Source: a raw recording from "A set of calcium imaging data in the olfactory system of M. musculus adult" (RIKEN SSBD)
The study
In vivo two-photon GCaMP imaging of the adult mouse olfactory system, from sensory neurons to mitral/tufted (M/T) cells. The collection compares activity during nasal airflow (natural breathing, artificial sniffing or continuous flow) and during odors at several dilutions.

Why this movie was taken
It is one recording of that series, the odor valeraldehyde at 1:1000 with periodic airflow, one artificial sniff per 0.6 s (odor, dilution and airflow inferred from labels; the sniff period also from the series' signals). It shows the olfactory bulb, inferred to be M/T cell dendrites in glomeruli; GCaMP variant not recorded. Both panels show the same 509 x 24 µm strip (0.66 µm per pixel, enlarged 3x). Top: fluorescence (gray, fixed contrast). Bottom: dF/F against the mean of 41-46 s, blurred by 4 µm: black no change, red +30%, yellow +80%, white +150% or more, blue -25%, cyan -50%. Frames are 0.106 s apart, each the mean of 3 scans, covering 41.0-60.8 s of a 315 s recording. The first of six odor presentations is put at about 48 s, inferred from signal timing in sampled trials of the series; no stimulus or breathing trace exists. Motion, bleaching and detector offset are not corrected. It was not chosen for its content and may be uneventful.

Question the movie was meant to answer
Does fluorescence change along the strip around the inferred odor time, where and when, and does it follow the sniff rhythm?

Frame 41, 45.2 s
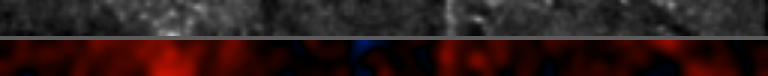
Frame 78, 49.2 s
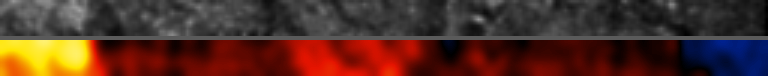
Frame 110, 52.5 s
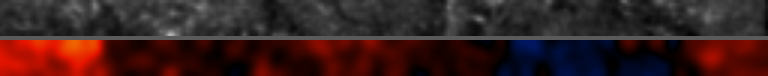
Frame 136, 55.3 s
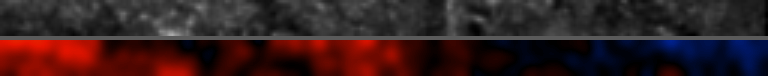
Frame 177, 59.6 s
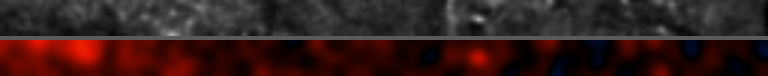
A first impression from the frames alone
The near-antiphase rhythm appears weakly before odor, so the burst may amplify it rather than create it. Seen: before odor this territory is slightly raised at 45.4, 46.1 and 46.6 s, when the large glomerulus and most of the strip are below their means. It is slightly low or patchily low at 45.2, 48.3 and 48.8 s, when they are above. After about 51.6 s the same opposition reaches 10-19%. My earlier notes said the timing was acquired only after the burst; these frames weaken that. Established: tufted and mitral cells can prefer different sniff phases. Inference: a subthreshold late-phase drive, or release from inhibition, exists with air alone, and odor raises its gain. This would be odor turning up an existing phase channel, not resetting phase.

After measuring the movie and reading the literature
Late rhythm mostly new after odor; spot preset
After an odor, a middle patch of a mouse olfactory bulb pulsed opposite to its neighbor in 15 of 15 sniffs, but before the odor it did so in only 3 of 13, except at one spot about 10 micrometers wide that did so weakly in 9 of 13.

The decisive tests, the same spot over the other five presentations and against an airflow trace, cannot be run here. In those available, the territory-wide claim comes out against the first reader.

The reader proposed that, in a mouse olfactory bulb under artificial sniffing, a middle territory already pulsed weakly opposite the large glomerulus before odor, and that odor amplified this. Averaged over the territory, it opposed the glomerulus in 3 of 13 pre-odor sniffs and 15 of 15 afterwards. Its pre-odor rhythm is significant but small, 3.6%, lagging by 46 degrees; afterwards it is 11.5% at -141 degrees. All 5 pre-odor windows and all 6 later windows agree. The listed frames are a selected minority, and 45.2 s does not show the pattern.

One site is an exception. Thirteen of 462 pixels, chosen from post-odor frames only, opposed the glomerulus in 9 of 13 pre-odor sniffs, at 7.3% and -160 degrees; afterwards in 15 of 15, at 33.9% and -138 degrees. No other window along the strip was significantly opposed before odor. Against it: the first half of the pre-odor period is not significant (p 0.063), masks of 173 pixels or more lose it, and regressing image shift leaves p 0.19. That shift is sniff-locked and predicts an effect about 35 times too small, but axial motion is untested.

Splitting each pixel into in-phase and late parts shows how the average changed. The late part went from slightly negative to clearly positive across most of the territory (21% to 90% of pixels), with a slope near 1 between the two maps, while the in-phase part stayed near zero. That resembles an added late rhythm more than amplification of a hidden one, though noise biases the slope low. It overturns my own first explanation. What is seen is the timing; the cause is untested. Extra late excitation and rhythmic suppression of raised activity look alike in this signal.

Could processing produce it? Three-scan averaging gives about 5.7 frames per sniff, enough for phase at this period but not for waveform. Area averaging hides the spot, so it matters. My blur does not create it: without it the spot is 9.1% at -155 degrees, though the movie itself is lightly smoothed. A single optical plane mixes neighboring processes. Uncorrected detector offset affects percentages, not phase.

The nearest opened paper, PMC7378796, reports air-only sniff locking and odor-evoked phase advance; PMC6597857 reports suppression by clean air. What remains is a modest local case from one presentation.

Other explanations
1. Reader's reading: an existing late-phase drive throughout C is amplified. For: the 13-pixel spot (4.5-fold, phase nearly kept), map similarity. Against: 3 of 13 sniffs, mean late part negative before odor, slope near 1. Territory-wide about 10%; at the spot only, about 25%.
2. Masked version: late drive hidden by in-phase light. For: gaps beside C carry in-phase rhythm of 0.006-0.009; subtracting it moves C's lag to +147 deg at full weight. Against: it does not reach -141, depends on an assumed weight, and the decomposition finds no in-phase excess in C. About 15%.
3. Troughs not peaks: suppression locked to inhalation becomes visible once activity is raised. For: the spot's 20th percentile rises from 0.91 to 1.32 of baseline; PMC6597857 says detection of suppression depends on baseline. Against: peaks rise more (1.10 to 1.85). dF/F cannot decide. About 35% as the mechanism, compatible with the above.
4. Motion at the spot: gradient estimate about 35 times too small, but regression weakens it; axial motion untested. About 15% for the pre-odor spot.
5. Selected frames on slow drift: accounts for the reader's territory-wide impression.

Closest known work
Nearest opened: PMC7378796 (passages read). Same: sniff-locked M/T activity without odor, cell-type-dependent phase, odor-evoked phase advance in putative mitral cells. Differs: single cells during odor in breathing animals.
PMC6597857 (passages read). Same: artificial inhalation, two-photon imaging; excitation or suppression by clean air; a tufted cell suppressed alike in air and odor. Differs: 0.25 Hz, somata; the passages read report no lasting post-odor rhythm.
Abstracts only, not opened: PMC8059884, PMC8578712, PMC5179112.
Left as possibly new: only the local case, a territory nearly opposite its neighbor for about 9 s after a burst, with one site already so in air. The general ideas are known.

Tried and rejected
Territory-wide pre-odor antiphase: rejected (3 of 13 sniffs, lag +46 deg). My earlier explanation by constant in-phase light plus gain: not supported by the two-component split. Neighbor-light subtraction: depends on assumed weight. In-plane motion: gradient estimate too small, regression ambiguous. A first motion script failed on a version error. Tests that could not be run: the other 5 presentations, an airflow trace, a reference color for motion, a no-odor recording.

